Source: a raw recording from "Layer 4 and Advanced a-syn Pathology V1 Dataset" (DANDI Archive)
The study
Alpha-synuclein preformed fibrils, which seed Lewy-like aggregates, were injected into mouse primary visual cortex (V1), and neuronal calcium was imaged there in vivo. Thy1-jRGECO1a mice cover the advanced stage (11-13 months after injection). The file does not say whether this mouse received fibrils or was a control.

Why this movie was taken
To record spontaneous activity, 12 months after injection, in a live mouse. Two-photon imaging of jRGECO1a, a red calcium indicator in excitatory neurons that brightens when they fire; it does not label aggregates. Left: fluorescence, fixed contrast. Right: same field, rise above each pixel's 30th percentile in this clip (dF/F), black 0% to white +37%; fine speckle is noise, embossed edges are tissue motion. The clip is raw frames 1315-1914 of 3000 at 10 Hz, four averaged per frame (0.4 s apart), 0 to 59.6 s from clip start. Frames were rigidly aligned (shifts up to 2 px), smoothed in time and space, and reduced from 512 to 320 px, so brief or faint events are blurred. Bleaching is uncorrected. Scale unrecorded; view may be rotated or mirrored.

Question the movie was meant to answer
What spontaneous calcium activity, if any, occurs in this field, where, when, and how synchronously?

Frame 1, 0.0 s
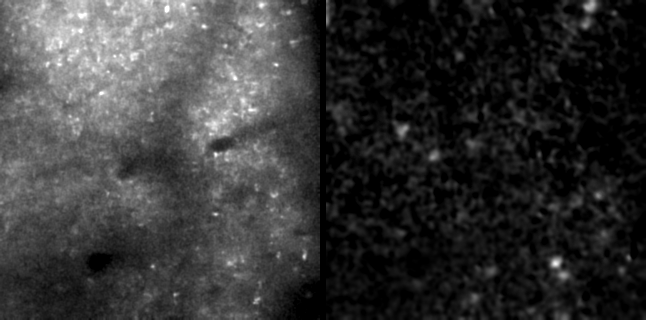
The excitatory neurons of this mouse's visual cortex are mostly quiet at this moment, with a few scattered sites active against a dim neuropil. When such a neuron fires, voltage-gated channels let calcium in and jRGECO1a brightens; in Thy1-jRGECO1a mice the signal then halves in roughly 0.1-0.2 s (PMC6181368), so a site that stays bright for a second or more has probably kept spiking. Spontaneous firing reflects recurrent cortical input, thalamic drive and behavioural state. Alpha-synuclein aggregates could disturb it by impairing synapses or neuronal health, but this mouse's treatment is unknown and aggregates are unlabelled.

The diffuse fluorescence is probably mainly neuropil, the mesh of dendrites and axons. Dark ovals and bands fit blood vessels and their shadows, which lack indicator. Many compact bright puncta could be small processes, indicator trapped in lysosomes (known for jRGECO1a, PMC4846379) or age-related lipofuscin, so resting brightness alone does not show firing.

In dF/F, the strongest signal is an adjacent pair of spots over a cluster of puncta, with weaker spots elsewhere, including two between the vessels and the brighter neuropil. These are probably somata or dendrites with raised calcium, already under way when the clip begins. A weak field-wide elevation of about 2% accompanies them, much smaller than the signal at the discrete sites.

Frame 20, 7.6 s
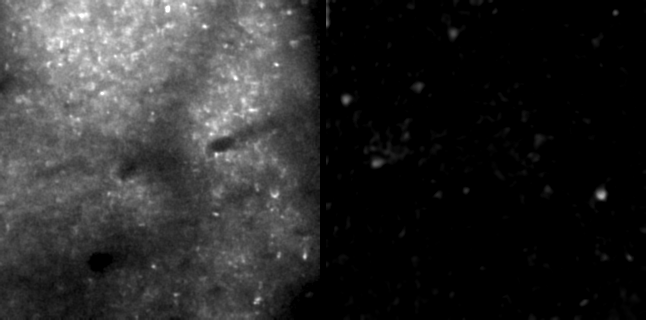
The excitatory neurons fire together in a short burst, then return to sparse activity. The pair active at the start has faded by 1.2 s, and different sites appear at 2.4 s. A probable soma below the oblique vessel then leads: it is already strong at 3.2 s and at the top of the dF/F scale by 3.6 s, when two sites beyond the vessel's far end join it. By 4.0 s about half a dozen compact sites on the side with the oblique vessel are active, with a row at the opposite upper margin. Recruitment thus takes nearly a second, and by 5.2 s nearly all have faded, which fits a short burst of spikes followed by calcium extrusion. Shared recurrent input or a change in arousal probably recruited this subset; tissue motion could contribute to the marginal row.

One site in that burst is quiet at 5.2 s, then strongly active from 6.0 to 7.6 s, so this is a separate, more sustained transient. Its raw fluorescence forms a cup, probably somatic cytoplasm partly surrounding an indicator-poor nucleus. Two sites near the far margin flare alongside it around 6.8-7.2 s, so it does not fire alone.

The weak field-wide elevation seen at the start comes and goes, and one such rise coincides with the burst at 4.0 s.

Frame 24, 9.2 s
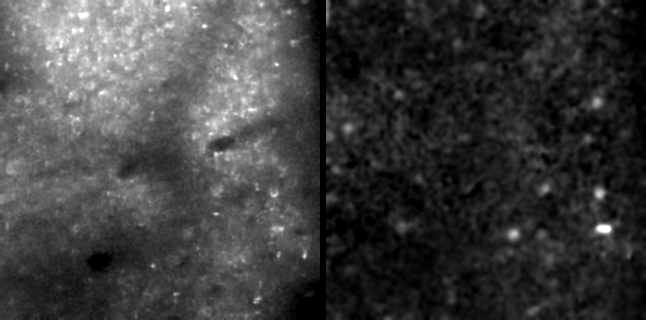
A local group of excitatory neurons becomes active one after another, mostly around the cup-shaped cell, whose own transient has now lasted since 6.0 s. Calcium rises at a two-lobed site beside it and at a weaker neighbour, the soma that led the 4.0 s burst, by 8.4 s; another site joins at 8.8 s and one further away is clear by 9.2 s. This staggered recruitment fits recurrent excitation or shared input reaching cells with different thresholds, though proximity does not show that they are connected.

The two-lobed site reaches the top of the dF/F scale at 8.8 s and stays there, so continued spiking probably outpaces calcium clearance. Its lobes rise together, fitting two parts of one cell or two coactive processes. Two of the weaker sites are broad, rounded patches in raw fluorescence, probably somata.

The field-wide rise returns between 8.4 and 8.8 s. The stable bright puncta do not brighten with such rises, as they would if laser power or detector gain had changed, so the rise probably reports calcium in neuropil and out-of-focus processes. Its timing fits synaptic input accompanying the recruitment.

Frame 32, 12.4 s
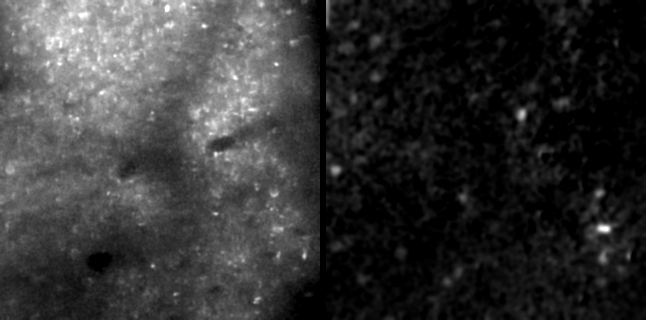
The local group of neurons quietens without falling silent, then part of it fires again alongside distant cells. The two broad sites and the upper member of the group fade by 10.4 s. The two-lobed site stays at the top of the dF/F scale until 10.0 s and drops to weak by 11.2 s, as spiking probably slows and pumps clear the calcium. The cup-shaped cell instead dips at 9.6 s, peaks at 10.4 s and remains moderately active at 11.2 s, so the neighbours are not locked together; it probably fired additional spikes.

From 11.6 s the two-lobed site rises again, reaching the top by 12.0 s with its lobes still rising together. A site near the upper margin brightens first, around 11.6 s, followed by a rounded patch at the far margin, probably a soma, and a site near the oblique vessel, consistent with another sparse burst recruited by shared input. The diffuse elevation is weaker than at 9.2 s, so this recruitment does not require a strong neuropil-wide rise. Edge signals beside the vessel suggest some tissue motion, which could contribute at bright puncta but less readily at the rounded patch.

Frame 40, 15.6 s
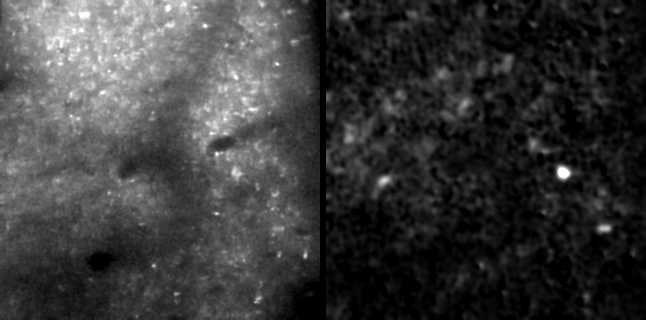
The burst that began at 11.6 s dies away cell by cell, and after a quieter moment around 14.4 s a new, differently composed burst begins. The far-margin soma fades by 12.8 s, while a site beyond the two-lobed one, on the side away from the cup-shaped cell, is at the top of the dF/F scale at 12.8-13.2 s and decays by 14.0 s. Local activity thus again moves between neighbours rather than switching on together.

Absent at 14.4 s, a site just below the oblique vessel is strong by 15.2 s and reaches the top of the dF/F scale at 15.6 s. A compact, rounded patch brightens there in raw fluorescence too, so this is probably a soma firing a train of spikes; it lies nearer the vessel than the soma that led the 4.0 s burst. The two-lobed site reactivates alongside it, its third transient since 8.4 s, suggesting a repeatedly recruited cell or process.

By 15.6 s an elongated site and several broader patches across the field also rise, with a diffuse increase strongest in the brighter neuropil. Shared input to somata and dendrites is plausible, but fine streaking there suggests tissue motion may contribute.

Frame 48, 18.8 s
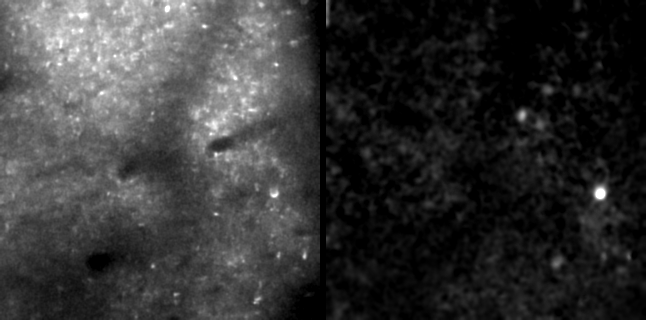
The burst ends and, after a lull around 17.2 s, the local group resumes firing through a different member. The elongated site peaks at 16.0 s, slightly later than the soma just below the oblique vessel, which stays at the top of the dF/F scale through 16.4 s. By 16.8 s the soma is only moderate and the elongated site weak, and by 17.2 s both are essentially gone, as is the two-lobed site, which fits spiking stopping and calcium being pumped out. Only a few sites are moderately active in the lull, including the one beyond the two-lobed site.

The broad patches in the brighter neuropil also strengthen at 16.0 s, then vanish by 16.8 s. This could be shared dendritic input ending, but the vessel's outline changes at the same time, so a small tissue shift may contribute.

A single compact site at the far margin then flares at 17.6-18.0 s. The cup-shaped cell, moderately active at 16.4-16.8 s, is at the top of the scale by 18.4 s and still there at 18.8 s, its raw cup brightening too. The two-lobed neighbour stays quiet, further evidence that they are not locked together. A weak pair beside the vessel joins at 18.8 s.

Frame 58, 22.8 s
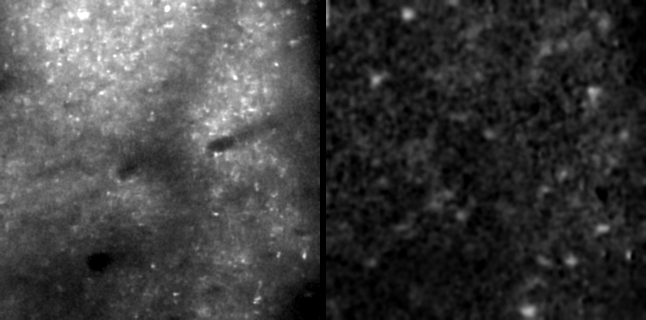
The cup-shaped cell stops its strong firing, and activity passes to weak, scattered sites before many rise together at 22.8 s. Its signal drops from the top of the dF/F scale to moderate by 19.6 s, lingers at 20.0-20.4 s and is nearly gone by 21.6 s. Clearance alone should take well under a second, so a few more spikes probably prolonged it. The brighter member of the pair beside the vessel lasts through 19.6 s but is gone by 20.0 s.

A rounded patch at the upper margin, probably a soma, is active at 20.0 s, faint at 20.8 s and active again from 21.6 to 22.8 s, so it probably fired in separate episodes. The soma just below the oblique vessel, which fired strongly around 15.6 s, is moderately active again from 21.6 to 22.4 s while most of the field is quiet.

At 22.8 s, about ten sites and the neuropil brighten, suggesting another weak shared input. The cup-shaped cell does not take part: it sits at its resting brightness, looking dark only because the neuropil around it is raised. The stable puncta keep their contrast, which argues against a focal shift as the cause of this synchrony.

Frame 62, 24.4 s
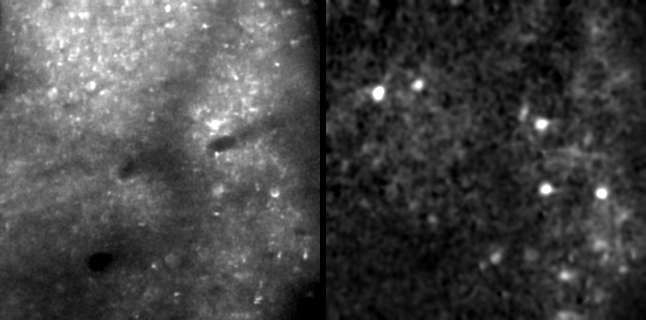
The excitatory neurons produce the most synchronous strong burst so far, building over about 0.8 s rather than switching on at once. The weak activity of 22.8 s fades by 23.6 s, just as a probable soma below the oblique vessel and a smaller site nearby begin to rise. This soma is the one that led the 4.0 s burst, slightly further from the vessel than the soma active at 22.4 s. It reaches the top of the dF/F scale by 24.0 s, when the cup-shaped cell and a site beside the vessel's end are only moderate. Both are at the top by 24.4 s, joined by two distant cells in the brighter neuropil that were weak or barely above background 0.4 s earlier.

Rounded patches brighten in raw fluorescence at both distant sites and below the vessel, fitting spiking somata. Recruitment across such distance suggests shared input or a state change, with recurrent excitation possibly adding the lag. The small early site is already fading. The neuropil rises by about 7% at the same time while the stable puncta do not brighten, so widespread synaptic or dendritic calcium probably accompanies the burst. An altered vessel outline suggests some tissue motion, but staggered onsets argue against it causing the whole burst.

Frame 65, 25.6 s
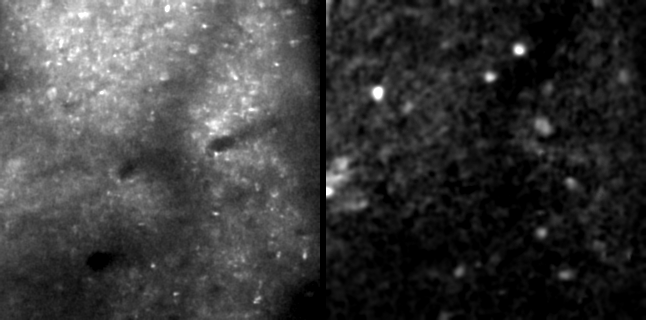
The synchronous burst reaches its widest extent at 24.8 s, then breaks up cell by cell while new neurons become active, so firing passes to a different subset. About nine sites are active at 24.8 s and the neuropil signal is at its highest so far, fitting strong shared input. A site near the lower margin, rising since 24.4 s, reaches the top of the dF/F scale then. The soma below the oblique vessel, among the first to rise, is already down to moderate at 24.8 s and faint by 25.2 s. The cup-shaped cell follows, moderate at 25.2 s and weak by 25.6 s, and the site at the vessel's end declines more slowly. One distant cell stays at the top of the scale throughout, probably because it keeps spiking. A thin streak extending from it, clearest at 24.8 s, is probably a dendrite sharing the calcium rise.

Two sites between this cell and the vessel become strong from 25.2 s. A rounded raw patch at the later one suggests a soma. Their delay fits recurrent spread or a second shared input. The diffuse signal falls by 25.6 s, so these late cells do not depend on a field-wide rise. Patches at the far margin also brighten, but the bright frame edge there makes motion a likely contributor.

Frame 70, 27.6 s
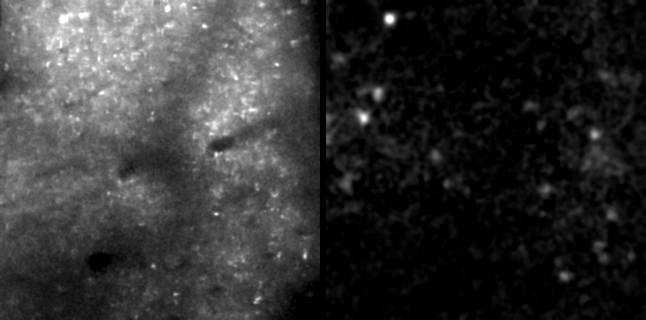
Firing passes to a new set of neurons in the brighter neuropil, while one or two cells near and below the oblique vessel fire again, so the synchronous burst ends in overlapping, prolonged activity rather than silence. The distant cell recruited at 24.4 s stays at the top of the dF/F scale until 27.2 s, then declines by 27.6 s, so it probably fired a train lasting about three seconds. A weak spot beside it appears at 26.4 s and seems joined to it by 27.2 s, fitting a dendrite, though it could be an adjacent cell.

A close neighbour emerges at 26.4 s and is at the top of the scale by 26.8 s. Another site near the upper margin rises from 26.0 s, reaches the top by 26.4 s and remains there, with compact brightening in raw fluorescence, probably a soma. Near the oblique vessel's end and near the lower margin, two sites that had fallen to moderate by 25.6 s recover, peaking at 26.4 and 26.8 s, which requires renewed spiking. Local excitation or shared input could explain these lags. The two late-burst cells are gone or faint by 26.4 s, so their firing was brief.

The far-margin patches largely fade as the frame-edge signal vanishes, strengthening the motion explanation. A diffuse rise at 26.8-27.2 s also ends by 27.6 s, while the strongest cells outlast it.

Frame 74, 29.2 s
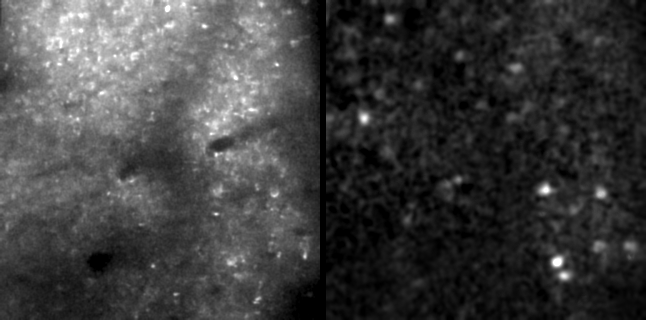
The excitatory neurons shift their firing back to the region below the oblique vessel, where a new burst builds over about a second. In the brighter neuropil the prolonged activity fades by 28.0 s and has nearly vanished at 28.4 s. The diffuse signal falls across the whole field too, while the stable bright puncta do not dim, so neuropil activity has probably dropped along with local spiking.

Against this dark background the same probable soma that led the 24.4 s burst, weak at 27.6 s, climbs steadily to the top of the dF/F scale by 28.8 s. A closely spaced pair further from the vessel brightens from 28.4 s, one of them the lower-margin site that had fired until 27.2 s. The cup-shaped cell appears faintly then and is strong by 29.2 s, while two broad marginal patches stay moderate. The lags fit shared input or recurrent recruitment.

At 29.2 s one site in the brighter neuropil is strong again, almost at the top of the scale, and the diffuse rise returns with it. This fits renewed firing there with widespread synaptic input, under half a second after the cells below the vessel reach their peak.

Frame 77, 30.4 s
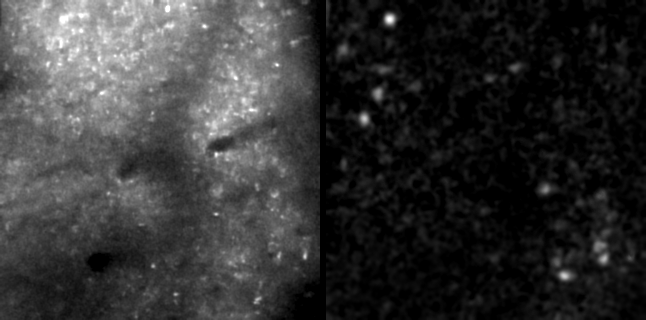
The burst that started below the oblique vessel widens into the brighter neuropil and then ends, in a second population event about as large as the one near 24.8 s. Around 29.6-30.0 s some nine sites are active at once, six of them strongly. The cells below the vessel lead by roughly half a second to a second, but the two regions overlap for most of the event. The cup-shaped cell weakens by 30.0 s. The soma below the vessel stays strong until then and is only moderate at 30.4 s.

In the pair further from the vessel, one member fades from 30.0 s as the other stays at the top of the dF/F scale. These different time courses suggest two separately driven cells or processes. A site next to one of the marginal patches appears at 29.6 s and peaks at 30.0 s, again a late recruit.

Across the field, a probable soma near the upper margin reaches the top of the scale by 29.6 s, and a neighbour of the already active neuropil site joins it. Shared input with cell-specific delays could explain this. The neuropil signal, high at 29.6 s, collapses by 30.4 s while the stable puncta do not dim, so the input probably ended for the whole field at once. The upper-margin soma stays strong through it, probably still spiking.

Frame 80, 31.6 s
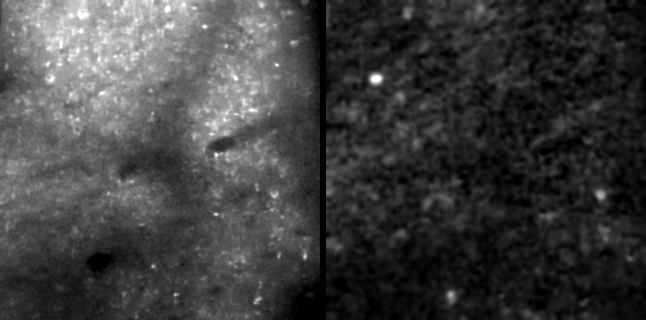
The excitatory neurons drop to near-silence, then a small, different subset starts firing. By 30.8 s the remaining sites below the oblique vessel and in the brighter neuropil are faint or gone, and the upper-margin soma is down to moderate. It vanishes by 31.2 s, so its train has probably ended and calcium is being cleared.

A cell in the brighter neuropil, undetectable at 30.8 s, is already strong at 31.2 s and reaches the top of the dF/F scale by 31.6 s. A compact, rounded patch brightens there in raw fluorescence, so this is probably a soma firing a train of spikes. The cup-shaped cell and a site near the lower margin rise more weakly over the same 0.8 s. Onsets this close across the field suggest shared input reaching few cells, though coincidence is possible.

The diffuse elevation returns too, with streaking along the vessel. Tissue or focal motion may therefore contribute to the weaker sites, but hardly to the compact, steeply rising soma.

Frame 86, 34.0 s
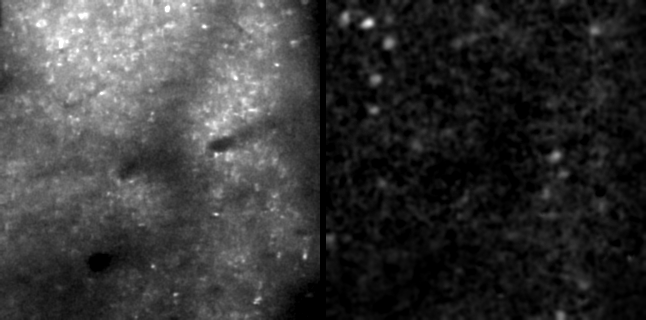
The excitatory neurons in the brighter neuropil keep firing as a relay, with each cell starting as others fade. The soma that led at 31.6 s stays near the top of the dF/F scale at 32.0 s, drops to moderate by 32.4 s, then holds a lower level through 34.0 s. Clearance alone should have continued, so it probably keeps spiking at a lower rate. The cup-shaped cell and the lower-margin site fade by 32.8 s.

A neighbouring pair rises from 32.0 to 32.4 s, but one member is gone by 33.2 s while the other lingers to 33.6 s, suggesting separate drive. A cell near the upper margin is already strong at 32.8 s and reaches the top at 33.2 s, its rounded raw patch brightening, so it is probably a spiking soma. An adjacent cell joins, and further sites start by 33.6-34.0 s, including one beside the oblique vessel.

These lags fit recurrent or staggered shared input. The diffuse signal eases at 34.0 s while the stable puncta keep their contrast, fitting waning neuropil input; the cup-shaped cell is simply at rest, yet new sites still emerge.

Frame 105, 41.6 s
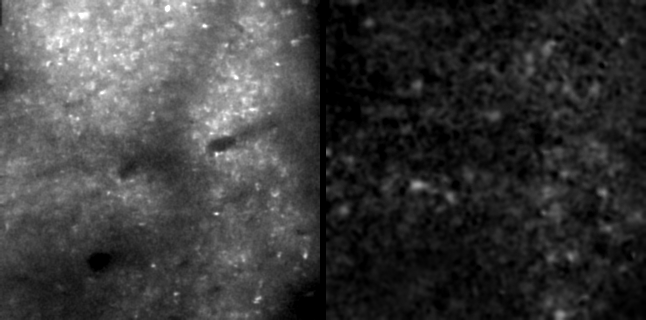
The excitatory neurons move their activity repeatedly between the brighter neuropil and the region below the oblique vessel, then settle into weak, scattered activity. At 34.4 s a cell near the upper margin and one at the lower edge reach the top of the dF/F scale together, with the soma below the vessel moderate, so distant cells are still recruited at once. The previous upper-margin leader has faded by 35.2 s, when a neighbour is strong; this soma, which also fired near 27 and 30 s, peaks at 35.6 s and is moderate by 36.4 s. The first is active again at 40.4 s, so the two probably fire separately. A compact soma at the vessel's end is at the top of the scale at 35.6-36.0 s but weak by 36.4 s, fitting a brief train of spikes.

Toward the lower margin, two close neighbours alternate. One is active at 35.2 s, the other dominates from 37.6 to 38.4 s, at the top of the scale, and still leads at 39.2 s; the first then leads at 40.4 s. Separate thresholds under shared input, or local recurrent drive, could produce this. Meanwhile a cell beyond the vessel flares at 38.4-38.8 s, and the soma just below the vessel is moderate at 40.8 s.

At 41.6 s no site fires strongly, though a linked pair near the smaller vessel is moderate. The diffuse rise, present at 37.6 s, returns, probably from neuropil input.

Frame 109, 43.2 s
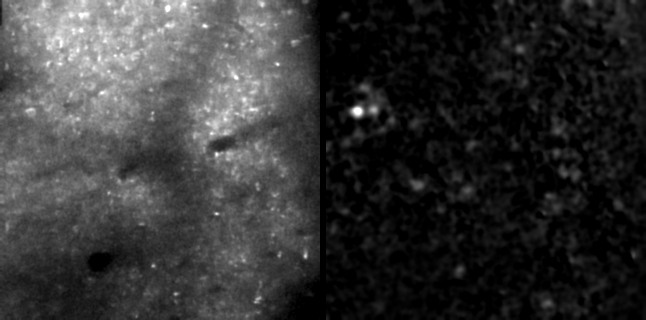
The excitatory neurons move from weak, scattered activity to a small, strong local burst at the edge of the brighter neuropil, away from the oblique vessel. One site there starts at 42.4 s and its immediate neighbour matches it by 42.8 s. By 43.2 s the neighbour reaches the top of the dF/F scale while the first wanes, so they are probably two separately driven cells or processes. A compact patch brightens at the stronger site in raw fluorescence, probably a soma firing a train of spikes. Fainter spots around them could be dendrites or weakly recruited neighbours.

The pair near the smaller vessel also separates: one member peaks at 42.0 s and fades by 42.8 s while the other persists, weakening the earlier impression that they are linked. A site between the two vessels fires only briefly, around 42.4–42.8 s.

The diffuse rise subsides after 42.0 s as the new burst grows, so a field-wide focal or brightness change is unlikely to explain it. Local recurrent drive or spatially restricted input fits better.

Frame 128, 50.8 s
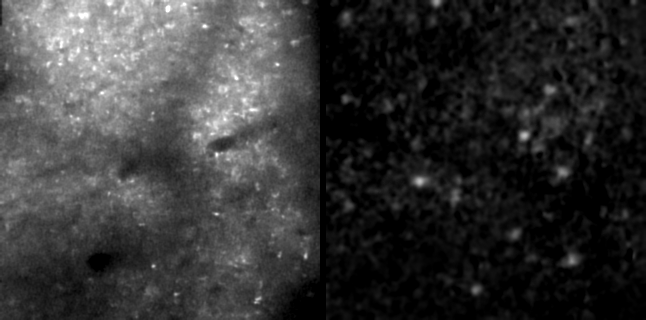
The excitatory neurons alternate between sparse local firing and broader, weaker recruitment. The strong site at the neuropil edge stays at its peak through 43.6 s but is faint by 44.4 s, so that burst was brief. At 45.6 s, about eight separated sites are active, including one close to the earlier pair and a strong one near the opposite margin. The site close to the pair reaches the top of the dF/F scale at 46.0 s, and as it fades a neighbour does so at 46.4 s, another short relay in the brighter neuropil.

By 47.2 s most are faint or gone, leaving the probable soma below the oblique vessel that led the 24.4 s burst and the cup-shaped cell. Both also brighten in raw fluorescence while the surrounding field is dark, good evidence of spiking. The soma is only a trace at 48.4 s while the cup-shaped cell stays strong, again showing independent time courses; a site near the lower margin joins it and is briefly the brighter. All three are undetectable by 49.6 s, when the field is nearly silent.

At 50.8 s, scattered sites rise together, including the persistent one near the smaller vessel. The diffuse signal also returns, so shared input to neurons and neuropil could recruit them.

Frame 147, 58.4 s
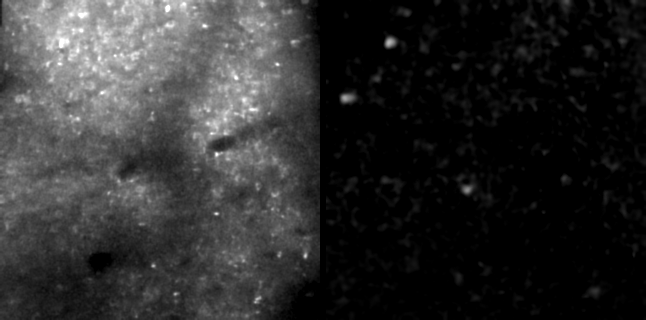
The excitatory neurons concentrate their activity in a few cells around the oblique vessel, then fall almost silent before a few distant cells become active. The soma just below the vessel, the one that fired at 15.6 s and not the one active at 47.2 s, is moderate at 50.8 s and at the top of the dF/F scale from 51.2 to 52.4 s, as a rounded patch brightens in raw fluorescence. It is weaker at 53.2 s but back at the top at 54.8-55.2 s, from renewed spiking, since clearance alone would only lower calcium. A second site, close to the vessel's far end, fires with its first train, peaking at 51.6 s and moderate by 52.4 s.

A cell across the vessel, moderate at 51.2 s and weak at 52.0 s, is at the top of the scale by 52.8 s and still strong at 54.0 s while the soma is down, so the two are not locked together. The diffuse signal is strongest around 51.6-52.0 s, with the first train, and the stable puncta do not brighten with it, so neuropil input probably accompanied that train; the second train occurs after it has subsided.

By 56.0 s only traces remain, with the neuropil low as well. Two far cells are briefly moderate at 56.8 s. At 58.4 s two compact sites in the brighter neuropil, far from the oblique vessel, are active with matching raw brightening, probably spiking somata; a weaker site appears near the smaller vessel. This is sparse recruitment without a field-wide rise.

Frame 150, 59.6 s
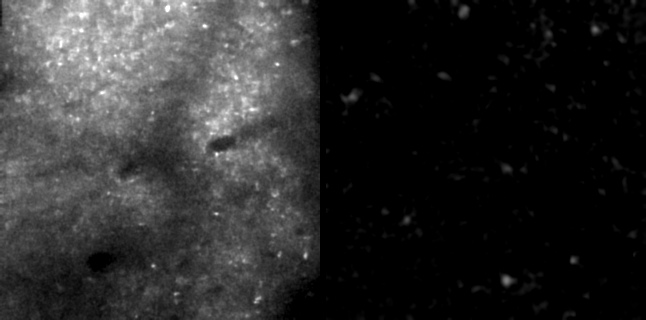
The excitatory neurons end the clip almost silent, with only weak, scattered activity. Both probable somata in the brighter neuropil fall together to moderate by 58.8 s. One is gone by 59.2 s and the other is only a trace, which fits spiking that has stopped and calcium being pumped out. The site near the smaller vessel fades too.

The cup-shaped cell is weakly active around 58.8-59.2 s and then fades, probably after a few spikes. A lower-margin site and an upper-margin site, faint at 59.2 s, become moderate at 59.6 s, so two distant cells may be starting to fire. An irregular signal also returns near one of the faded somata, but the last frame is grainier, so the faintest patches may be noise.

No field-wide rise occurs. Over the whole clip, activity was sparse and mostly staggered, with two brief, partly synchronous population events near 24.4-24.8 s and 29.6-30.0 s. That pattern alone cannot reveal whether alpha-synuclein pathology is present.

